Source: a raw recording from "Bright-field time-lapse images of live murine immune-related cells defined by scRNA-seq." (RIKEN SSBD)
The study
The depositors filmed single live mouse cells, then isolated each with an automated cell picker and assigned its type by single-cell RNA sequencing. One set covers three cell lines (T cell, leukemia, hematopoietic progenitor); another covers primary blood CD4+ T, CD8+ T and B cells.

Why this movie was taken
It is one of many recordings pairing label-free images with a sequencing-based identity, and was not chosen for a particular event. The cell was typed as leukemia line; the lines appear to have been imaged as a mixture (inferred from the file name). Greyscale bright field, Nikon Ti2-E, 20x objective, one focal plane, no reporter: brightness is optical contrast and depends on focus. 30 frames, 1 min apart, 0 to 29 min. The field is 32 x 32 µm, enlarged 4x (bicubic) to 400 x 400 px, 0.08 µm per pixel, with one fixed contrast. The crop appears re-centred on the cell in each frame, so travel cannot be measured and debris or neighbours may shift; any other cell in view is of unknown type. No treatment, stimulus or control is recorded; medium, temperature and substrate are unknown.

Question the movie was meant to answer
No specific one is stated; what do the cell's shape, outline and internal texture look like over 29 min, and do they change?

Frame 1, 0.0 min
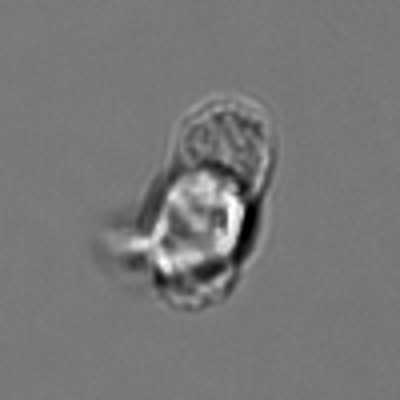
The subject is a single live mouse cell, typed by sequencing as the leukemia line, filmed without labels, so contrast comes from refractive index, thickness and focus. Blood-lineage cells like this keep their shape through a thin actin-myosin cortex under the membrane. Where actin polymerises, the edge can spread into a thin sheet; where the cortex contracts or detaches, the membrane can round up or bleb. With no stimulus recorded, the movie probes how much the cell remodels itself over half an hour.

The cell is already strongly asymmetric rather than a resting sphere. A thick, high-contrast body about 8 to 9 µm across probably holds the nucleus and most of the cytoplasm. From one end extends a broad, low-contrast lobe with a smooth margin and fine internal texture, which suggests thin, spread cytoplasm; a clear, freshly inflated bleb would usually look emptier. A smaller lobe sits at the opposite end, and a blurred process projects from the side, apparently out of the focal plane. The whole is about 17 to 18 µm long.

This fits a polarised, possibly migrating cell, but one frame cannot show which end leads. In two other cells filmed from this line, ragged, out-of-focus processes usually lead and a smooth, granule-rich knob trails, so the granular lobe here need not be the front. It could also be a second cell pressed against the first.

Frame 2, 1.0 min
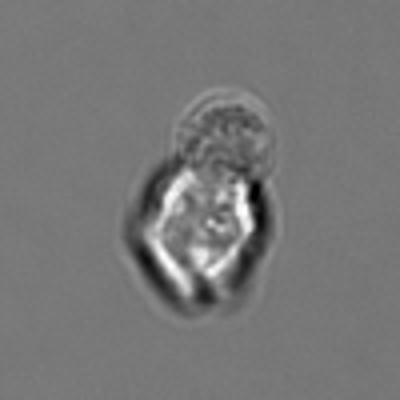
The cell is remodelling its cortex within a single minute, far too fast for growth or new gene expression, so existing actin and myosin are probably being rearranged. The side process, some 4 to 5 µm long, is no longer visible, and the small lobe at the far end has given way to a body that tapers with straight, angular flanks. Contraction could have drawn the process in, although it was already out of focus and may simply have swung out of view. The far end was not drawn in: measured against the fixed background, it lies about 1 µm farther out, so the small lobe was probably overtaken by the body extending that way.

The broad lobe persists, its tip drawn back by about half a micrometre, and total length stays near 18 µm, so the cell has redistributed its contents rather than rounded up. The dark arc between lobe and body has largely gone and granular texture now runs across the junction, which favours one continuous cell over two in contact without settling it. A thin clear rim lies outside the granules at the lobe's tip. Because that tip is not advancing, the rim is more simply a margin free of organelles than a growing actin edge.

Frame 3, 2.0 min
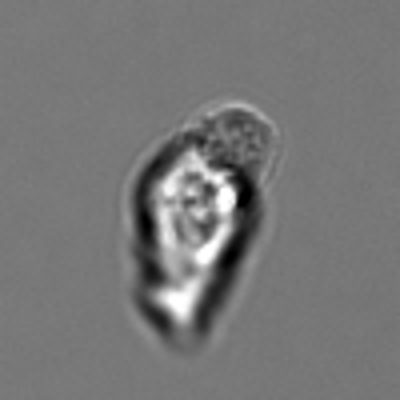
The cell is stretching along its long axis and narrowing, its body drawn out into a tapered end opposite the lobe. Overall length rises from about 18 to 20 µm, while the widest part of the body slims by 1 to 2 µm. Against the fixed background, nearly all of the gain comes from the tapered end, which reaches about 3 µm farther out while the lobe's tip draws back slightly. A uropod, the myosin-rich rear of a migrating leukocyte, would follow the cell rather than push away from it, so this end behaves more like a protrusion, filled by cytoplasm squeezed from narrowing flanks. Its blurred tip may be lifting off the substrate, and a cell tipping over would also lengthen.

The granular lobe has become smaller and shifted to one side of its end of the body. Granules now come closer to its tip, narrowing the clear rim, most simply because the edge has drawn back.

The dark boundary between lobe and body has returned, so its loss at 1.0 min was weak evidence for a single cell; it may mark a changing step in thickness, but a second cell remains possible.

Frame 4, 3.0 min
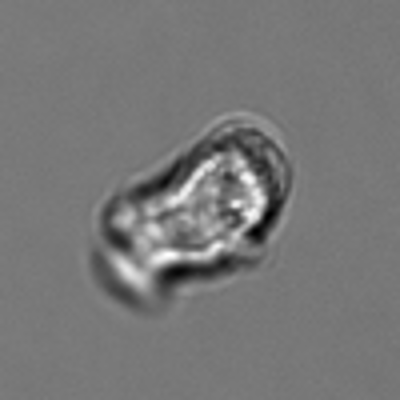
The cell body has advanced into its own lobe. The broad granular lobe, which stood several µm beyond the body a minute ago, is now a crescent roughly 2 µm deep wrapped around the thick body's near end. Against the fixed background the lobe's tip has stayed within about half a micrometre, so the body came to the lobe rather than the lobe withdrawing into it. Contraction of the far end, pushing nucleus and cytoplasm forward, would produce this. A separate neighbour now seems less likely, because one smooth outline encloses both parts, but a tilt bringing the lobe over or under the body remains possible.

The long axis has swung by about 35 degrees and overall length has eased from about 20 to 19 µm, so the stretch at 2.0 min was brief. The tapered end has drawn back by 3 to 4 µm along the old axis and swept sideways into a blunt, blurred foot set off by a notch. It therefore behaves now as the withdrawing end, although it was reaching outward a minute earlier. Granular contents stretch along the new axis, suggesting that the interior, possibly including the nucleus, deforms with the cortex.

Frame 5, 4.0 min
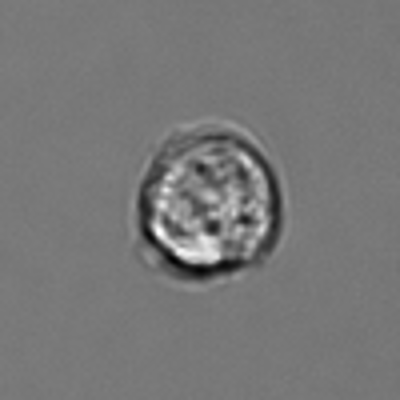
The cell has lost its elongated form and is now nearly round, most simply because it pulled its blurred foot in toward the lobe end within the minute. Its long axis falls from about 19 to 12 µm, and the foot and notch are gone. Against the fixed background the foot's side withdraws by more than 5 µm, while the edge at the lobe end stays put or advances by about 1 µm. The cell's centre therefore shifts by about 4 µm toward the lobe, a real step of travel with the lobe end leading or anchored. Actomyosin tension spread around the whole cortex could do this, the cell growing taller as its footprint shrinks. The already defocused foot makes another reading possible: the cell may have swung upright and is now seen end-on. Its present width, 11 to 12 µm against roughly 9 to 10 µm across the body before, favours at least some true rounding.

A low-contrast crescent on one flank may be what remains of the spread lobe, and a faint bump nearby may be residual membrane. Granules no longer align along an axis but scatter across the interior, with several compact dark ones, probably organelles or vesicles, now in focus. One compact outline further weakens the two-cell idea, unless the recentred crop has followed only one partner.

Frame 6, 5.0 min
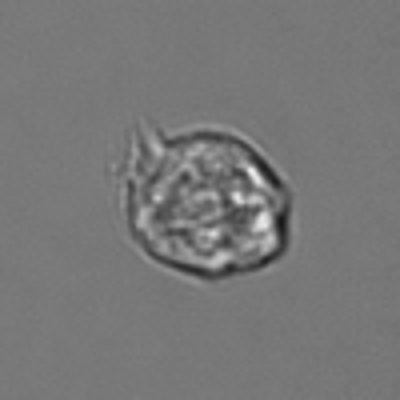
The cell is breaking its round symmetry again and extending new protrusions within a minute of compacting, so the rounding was a brief pause in remodelling rather than a stable state. Two or three thin, pointed processes, about 2 to 3 µm long, now project from one flank, close to where the low-contrast crescent lay. Against the fixed background they reach up to about 2.5 µm beyond any ground the cell covered in the earlier frames. Retraction fibres would be left on ground the cell had occupied, so these are probably new outgrowths, with actin polymerising into spikes or a folded ruffle.

The rest of the cortex has become faceted, with blunt corners joined by straighter flanks, suggesting uneven tension or local attachment. The body widens from about 11.5 to 13 µm, and its heavy basal-looking shading on one side fades to a thinner rim, consistent with slight flattening, though tilt or focus could contribute. The compact dark granules give way to ring-like and patchy texture, so the organelles have moved or left focus; a central ring, about 3 µm across, could be a vesicle or nuclear detail.

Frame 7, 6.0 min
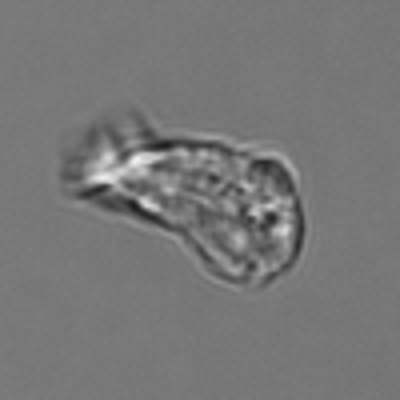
The cell has re-polarised and is advancing from the flank that bore the spikes, stretching within a minute from about 13 to 20 µm into a club shape. Against the fixed background the narrow end reaches about 6 to 7 µm into new ground while the broad, smoothly rounded end is drawn along behind, so the cell's centre moves about 4 µm in the narrow end's direction. That makes the narrow, blurred end with its fanning processes the likely front, probably an actin-driven ruffle lifted off the substrate, and the broad end the rear. In two other cells filmed from this line, ragged, defocused ends also usually lead. Contraction of the cortex around the broad end could help push cytoplasm forward, although a cell tipping over from an end-on view would also lengthen.

Dark granules now cluster mainly in the broad half, which fits a rear: in migrating T cells, endo-lysosomes gather at the uropod [PMC13503823]. Faint streaks run lengthwise, so the interior is deforming with the cortex. The compact state at 4.0 to 5.0 min was therefore reversible.

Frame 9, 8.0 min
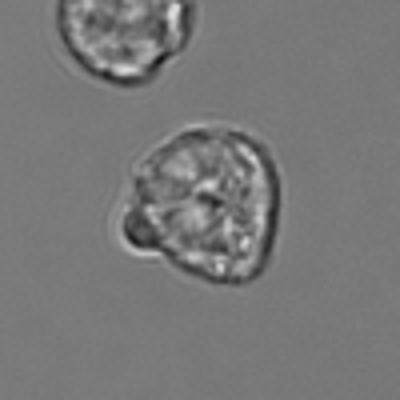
The cell consolidates its advance and then becomes compact again, its cortex having alternated between stretched and contracted states. By 7.0 min the narrow front is replaced by a broad cap with a thin double margin, while granules stay concentrated at the trailing end. Against the fixed background the cell gains ground around this cap, withdraws the tip of the fan and pulls in its rear, so cytoplasm probably flowed forward into the front and the centre moves on by about 2 µm. Reorientation toward the focal plane could contribute to the change in shape.

By 8.0 min the long axis has shortened from about 16 to 12–13 µm, and the centre moves less than 1 µm more. A smooth, dark knob, about 3 µm across, now protrudes from one flank. It could be a bleb or a contracted remnant of a protrusion. Two pale domains flank a dark central cleft, perhaps a folded nucleus or large vesicles.

A neighbour comes into view, its gap narrowing from roughly 10 to 5 µm. The subject shifts too little to account for this, so the neighbour itself moved closer, by crawling or drift.

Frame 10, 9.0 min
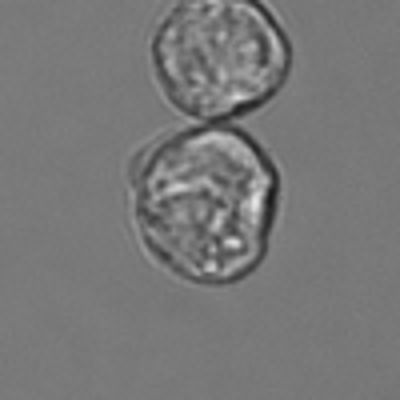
The cell has drawn in its knob and now touches its neighbour. The roughly 3 µm protrusion is gone and the flank runs smoothly across its site. Two bright granules near the end away from the neighbour keep almost the same places, arguing against the whole cell rolling the knob out of view. Actin reassembling under the membrane and pulling it inward is the likely cause; blebs in other cells often retract within a minute or so, which fits a bleb better than a lasting tail.

A thin, low-contrast crescent, about 1 µm deep, now lies farther along that flank, nearer the neighbour, perhaps a new veil of membrane. The pale domains and cleft give way to a curved band around a rounded region, possibly a shifted nuclear boundary.

The remaining 5 µm gap has closed to a narrow point. Neither cell flattens against the other, so nothing yet shows adhesion, and drift could have brought them together.

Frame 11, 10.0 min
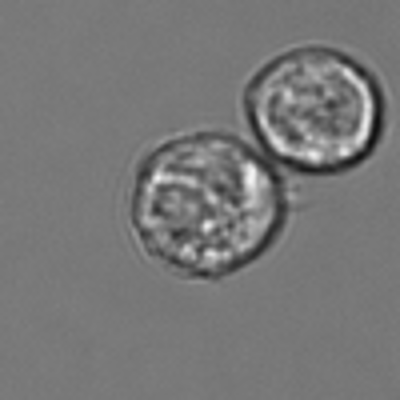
The neighbour has slid or rolled about 40 degrees around the leukemia cell, some 8 to 9 µm of arc, while the centres stayed 11 to 12 µm apart. The subject's curved internal band and flank patch keep roughly the same orientation, so the two did not turn as a rigid doublet. That points to a weak or easily shifted contact, with crawling or drift supplying the movement. Their rims now abut over perhaps 2 to 3 µm rather than at a point, but without clear mutual flattening this is not evidence of firm adhesion.

The leukemia cell itself is rounder, about 12 µm across, its angular flank smoothed, which suggests more even cortical tension. The thin crescent is gone, so that veil was short-lived or has left focus. Faint, feathery processes 1 to 2 µm long now project beside the contact. They could be new actin-based protrusions or membrane strands left as the neighbour moved past. Bright granules have shifted 2 µm or so toward the interior, so organelles keep moving beneath a quieter outline.

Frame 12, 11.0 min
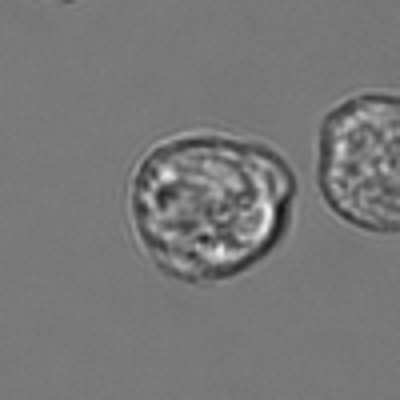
The two cells have separated within a minute, and the leukemia cell has pushed out a local bulge near the former contact. The gap is now about 2 µm and the centres have moved from about 11 to 14 µm apart. No membrane tether is visible, confirming that any adhesion was easily broken, though crawling and drift remain indistinguishable.

The bulge is about 5 µm wide and 1.5 to 2 µm deep, ending in a sharp notch. Cytoplasmic pressure behind a weakened or detached patch of cortex could inflate it like a bleb. A curved line inside may be the older cortex, or simply a fold, so an actin-driven lobe remains possible. The feathery processes are gone, perhaps absorbed into it. Its position hints at a contact effect, but this cell made similar protrusions before contact.

The neighbour now has a flattened facing side and a thinner rim, so it is probably remodelling too, although tilt or focus could contribute.

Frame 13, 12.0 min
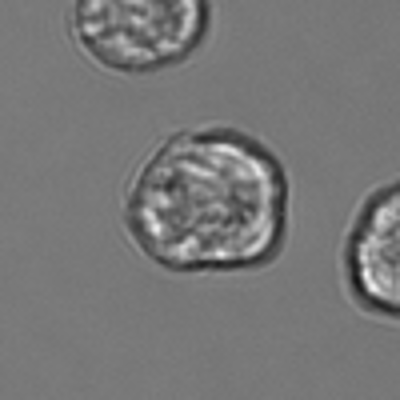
The leukemia cell has absorbed its bulge within a minute: the notch is gone and a smooth, continuous rim now runs along that flank. Actin rebuilding and contracting under the membrane would explain this, and the short life favours a bleb over an actin-driven lobe. Internal landmarks have changed too much to exclude the cell rolling the bulge out of view.

Its opposite end now draws into a blunt corner between nearly straight, thin-rimmed flanks, while size changes little (about 13 to 12.5 µm long). This suggests uneven cortical tension or local spreading.

The gap to the former contact partner widens from about 2 to 5 µm, and a second neighbour has come into view. If it is the cell whose edge was just visible a minute ago, both neighbours moved roughly the same way relative to the subject, by some 6 to 8 µm. The subject did not cause this: its centre shifts by less than 1 µm against the fixed background. The neighbours are therefore moving past it, either crawling at a speed other cells of this line reach or carried by drift that the subject resists, perhaps because it is better attached.

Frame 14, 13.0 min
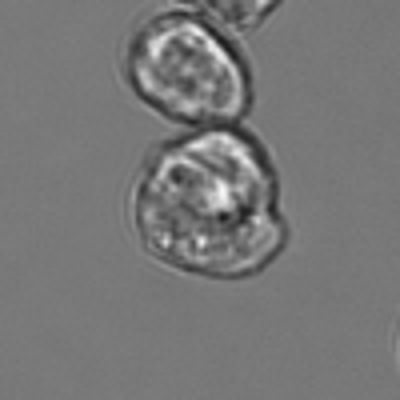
The leukemia cell has been met by a neighbour again and has pushed out a new lobe on the side away from it. The lobe starts at a sharp notch and runs along a thin-rimmed flank. A dark spot and oblique streaks in the opposite half keep nearly the same places, though the rest of the interior has changed too much to exclude some rolling. Cytoplasm pressing through a weakened patch of cortex would explain the lobe, though actin-driven spreading is possible. Its position weakens the idea that contact triggers these bulges.

The blunt corner has rounded off, so it was not a lasting front. If the neighbours are the same cells as a minute ago, both have again shifted roughly together by some 6 to 9 µm, while the subject's centre moves by less than 1 µm against the fixed background. The neighbours are doing the moving, so the lobe is not the rear of a travelling cell but a local swelling of one that stays in place. The cells share a dark boundary of about 3 to 4 µm without broad flattening, so adhesion remains unproven.

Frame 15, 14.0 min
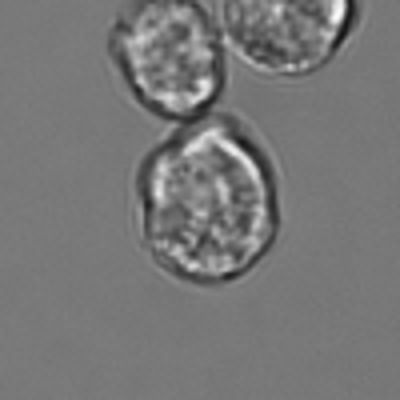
The leukemia cell has absorbed its lobe within a minute, as it did at 12.0 min, and is now extending slightly toward its neighbour. The notch has smoothed into a shallow corner, and the cell narrows from about 12 to 11 µm while lengthening to about 13.5 µm. Cortex rebuilding and contracting under the lobe could return its cytoplasm to the body. The dark spot and oblique streaks have given way to finer granules, however, so rotation or refocusing remains possible.

At the contact end, a blurred, low-contrast cap about 1 to 1.5 µm deep lies outside two bright lines meeting at an angle. It is probably a thin membrane veil or shallow bleb, though tilt could produce it. The cell's centre shifts by only about 1 µm, toward this cap, so it is changing shape almost in place.

The contact has shifted by about 2 µm and narrowed, and the neighbour has changed shape, so the junction remains labile. The second neighbour has come about 3 to 4 µm nearer while the first has barely moved. Unequal shifts like this fit cells moving independently better than one current carrying them all, although cells in contact may also hold each other back.

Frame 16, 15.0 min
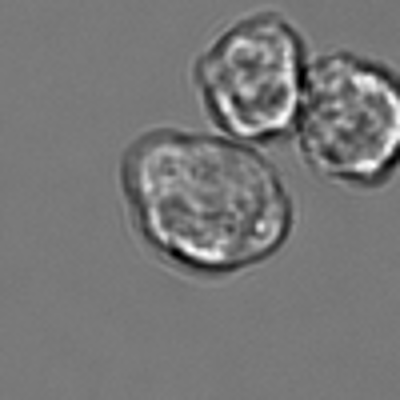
The leukemia cell has elongated along a new axis, stretching from about 13.5 to 15 µm with its long axis turned by roughly 50 to 60 degrees. The cap facing the neighbour is gone, and a broad, low-contrast one about 1.5 µm deep now covers the end away from it. A dark patch and the bright margin beside it keep nearly the same places, so the cell probably withdrew one protrusion and built another, by actin-driven spreading or shallow blebbing, though rotation is not excluded. The thinner rim and softer interior contrast suggest slight flattening or a focus change. A bright granule about 1 µm across is probably a vesicle or droplet.

If the neighbours are the same cells, both shift about 5 to 6 µm or more relative to the subject, away from its cap. The subject's own centre moves by less than 1 µm against the fixed background, so the cap is not driving it forward and the neighbours are travelling past. They also close on each other and touch, so they move independently as well. Elongation here is not accompanied by the travel seen at 6.0 min, perhaps because the cap is not gripping the substrate.

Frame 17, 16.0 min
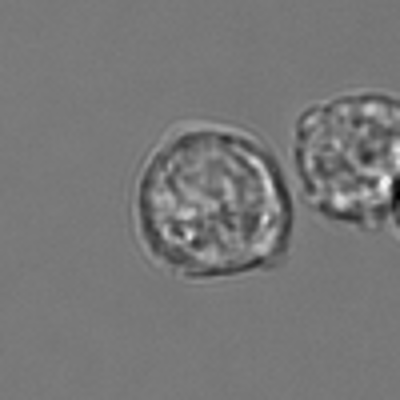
The leukemia cell has rounded up again, losing the elongated form it took a minute ago: its long axis falls from about 15 to 12 µm, and the broad cap is gone. Tension spreading around the actin-myosin cortex probably drew the cap back into the body, so this protrusion was as short-lived as earlier ones. The cell's centre shifts by about 1 µm away from the old cap side, as expected when a protrusion is withdrawn rather than followed. A thin crescent, about 1 µm deep, beside the old cap site may be its remnant or new membrane, and a small blurred flap persists or forms on the opposite side. Nested curved lines now lie under the flank facing the neighbour, perhaps folds of cortex or nuclear envelope. Granules are rearranged enough that rotation could contribute.

The cell is also separated from the neighbour in view by about 1 µm. The lumpy outline and coarse texture of that neighbour resemble the second of the two cells seen a minute ago, which would mean a shift of about 4 µm; if it is instead the cell that was in contact, it has moved some 10 to 11 µm. Either way the neighbour, not the subject, supplies most of the movement.

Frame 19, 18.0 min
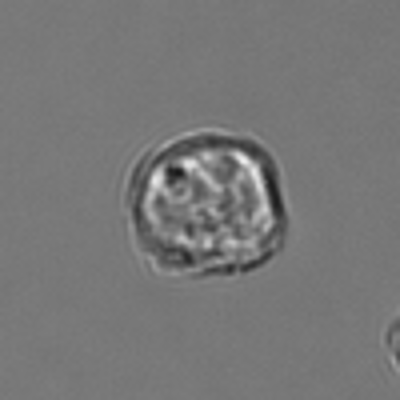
The leukemia cell holds its rounded form for two minutes, staying about 12 µm across, so cortical tension probably remains fairly even while smaller parts of the edge keep remodelling. The thin crescent is gone by 17.0 min, suggesting a transient veil. By 18.0 min a ledge about 1 µm deep and a split, layered rim mark the flattened flank opposite, perhaps a shallow bleb or folded membrane. The small blurred flap persists beside it, arguing against much rolling.

A dark band 1 to 1.5 µm wide now separates most of the outline from a bright, angular inner boundary. Organelles may have drawn inward from the cortex, although a focus shift could widen the rim in the same way. A dark spot sharpens beside a ring about 1 µm across, probably vesicles coming into focus.

If the neighbour is the same cell, its gap grows from about 1 to 5 and then 11 µm. The subject shows no clear front and its centre moves by only about half a micrometre per minute against the fixed background, so the neighbour is the one leaving. It carries no visible tether, and the subject is not dragged after it.

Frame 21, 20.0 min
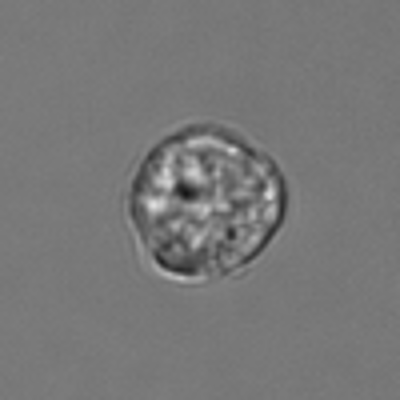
The leukemia cell stays rounded, at about 12 to 12.5 µm, while local tension in its cortex keeps shifting. By 19.0 min the layered, flattened flank has given way to an angular, faceted outline. By 20.0 min most corners have softened, leaving a shallow bulge about 4 µm wide where the ledge stood and a slight dent on the opposite flank. Cytoplasm pressing against a weaker patch of cortex could produce the bulge, though a tilted edge would look similar.

The dark band under the membrane narrows stepwise and granules again reach close to the edge, so any inward drawing of organelles was temporary; a focus change could explain both states. The dark spot now lies 1 to 1.5 µm deeper, where the ring was at 18.0 min. Either a vesicle moved inward, or the ring itself darkened as its focus changed.

No neighbour is in view from 19.0 min, yet the outline keeps changing, which suggests that contact is not needed for this remodelling.

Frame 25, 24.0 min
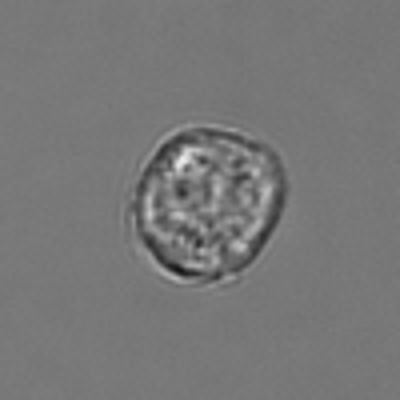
The leukemia cell keeps remodelling its cortex without elongating, so the rounded state begun at 16.0 min is still active. It flattens slightly to an oval of about 13 by 11 µm by 21.0 min. By 22.0 min it has pushed a broad, low-contrast lobe some 1.5 to 2 µm beyond one flank, which subsides by 23.0 min. A smaller bulge, about 3.5 µm wide and just over 1 µm deep, then appears near the 20.0 min bulge and is smooth again at 24.0 min. These brief swellings fit shallow blebs that the rebuilt cortex pulls back. A bright granule stays in nearly the same region from 21.0 to 23.0 min, arguing against much rolling.

A finely textured, rounded area about 5 to 6 µm across at 21.0 min is probably the nucleus. A bright arc opposite the broad lobe at 22.0 min might mark contents drawn off the membrane, though a focus change could produce it. No neighbour is in view, so contact is again not needed for this remodelling.

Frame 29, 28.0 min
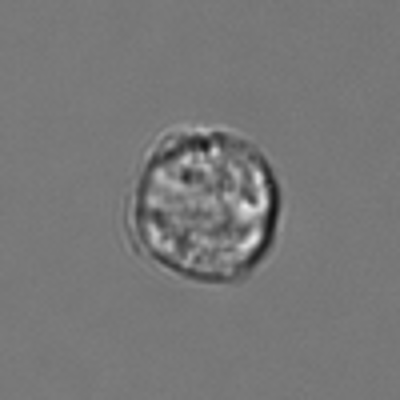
The leukemia cell stays rounded, between about 11 and 12.5 µm across, while its cortex yields in one small patch after another. By 25.0 min the flattened flank of 24.0 min has filled out into a smooth, low-contrast ledge about 1 µm deep, probably a shallow bleb or membrane veil. At 26.0 min a slight dent lies farther along the same side, and by 27.0 min that flank is smooth again. A bead less than 1 µm wide appears at the edge at 27.0 min, too brief to tell a microbleb from debris. At 28.0 min a new low-contrast flap, about 5 µm wide and 1 µm deep, lies outside a dark line that may be the older cortex, as expected if membrane lifts from it.

From 25.0 to 27.0 min a bright inner arc under the rim shifts along the cell's edge, then breaks into patches. The granular contents may be drawing away from the cortex and returning, but focus or slow rolling could do the same. The cell shows no lasting front, so the early elongation has not resumed.

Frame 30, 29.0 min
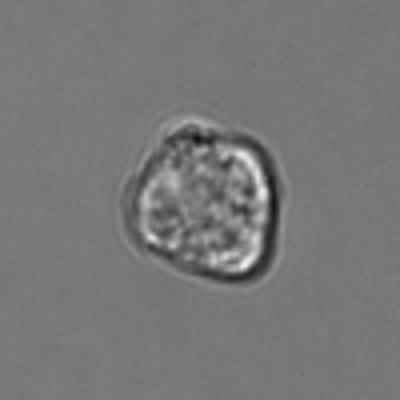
The leukemia cell ends the movie still compact, about 12.5 to 13 µm across, but uneven cortical tension has changed its round outline into a faceted one. Two flanks straighten and meet at a blunt corner. The flap of 28.0 min has not been absorbed; it becomes a narrower cap, set off by a shallow dent. A dark spot at its base barely moves, arguing against much rolling. On the adjacent flank, a faint double edge has grown into a low-contrast ledge about 1 µm deep and 5 to 6 µm long, probably a shallow bleb or membrane veil.

A bright inner boundary reappears along both flanks beneath a wider dark rim. Granular contents may have drawn away from the cortex, as suggested at 18.0 min, but a focus shift would look the same.

Over 29 min, the cell moved from repeated elongation to a rounded state with local remodelling. Without a stimulus or marker, the cause of that switch remains unknown.

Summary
This leukemia-line cell behaves as a pressurised body held by a thin cortex, presumably actin-myosin, whose local tension sets its shape. Early on it switched repeatedly between stretched and compact states: it was 17 to 20 µm long with a thin lobe at 0 to 3 min, nearly round at 4 min, spiked and faceted at 5 min, club-shaped and about 20 µm long at 6 min, and compact again by 8 min. Changes within a minute fit rearrangement of existing cortex and cytoplasm better than growth, although tilting may have exaggerated some of them. These shape changes carried it. Against the fixed background its centre moved about 8 µm net by 8 min, in steps of up to 4 µm per minute, and at 6 min the spiked, defocused end led. It then stalled, ending only about 2 µm from its 8 min position. From 9 to 15 min moving neighbours touched and left it while bulges came and went at 11 to 14 min; it elongated to 15 µm at 15 min without travelling. From 16 min it stayed compact, at 11 to 13 µm, but shallow lobes, flaps and dents continued to the faceted outline at 29 min. Blebbing probably explains many of these, though no marker shows the cortex directly.

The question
The movie answers the question partly. It clearly shows that shape and outline change throughout: the elongated, two-part form at 0 min, spiked polygon at 5 min, notched bulge at 11 min, round form at 16 min and faceted form at 29 min are distinct. Internal texture also changes, from a high-contrast body with a finely granular lobe to granules, rings and curved bands, and finally a patchy interior inside a bright boundary. Those changes are less certain biologically, because one focal plane cannot separate organelle movement from rotation or refocusing. The background links every frame in a continuous track, which supports one cell having been followed. One cell cannot show which features typify the line: of three other leukemia cells viewed, two stayed elongated and motile for much of the half hour and one stayed round and nearly still.

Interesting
1. Travel stalled after about 8 min, around when a neighbour first arrived, and elongation largely stopped after 15 min, while small edge changes continued. Whole-cell polarity and local cortical yielding may be controlled separately, or the cell may have lost grip or responded to contact. Imaging alone is a weaker explanation, since two other cells of the line kept moving when filmed at the same interval. I am confident in the pattern, but not in its cause. Longer films of many cells, with light dose, substrate adhesion and contact varied, would test this.

2. Bulges at 11 and 13 min each disappeared within about a minute, close to the 1 to 2 min retraction reported for blebs in other cells [PMC4632591]. They are probably blebs, with moderate confidence. Imaging membrane and F-actin every few seconds should show membrane swelling ahead of actin, followed by cortex rebuilding; Arp2/3 and myosin inhibitors would help separate blebs from actin-driven lobes.

3. Contacts at 9 to 10 and 13 to 15 min shifted or broke within minutes without broad flattening. The subject stayed almost in place while neighbours often moved by 5 to 9 µm in a minute, so adhesion was too weak to hold them or drag it along. I am moderately confident of that. Crawling is plausible, as other leukemia cells reach such speeds, but a current passing a better-attached subject is not excluded. Uncropped tracking with beads reporting flow, labelled cell types and adhesion-blocking antibodies would test this.

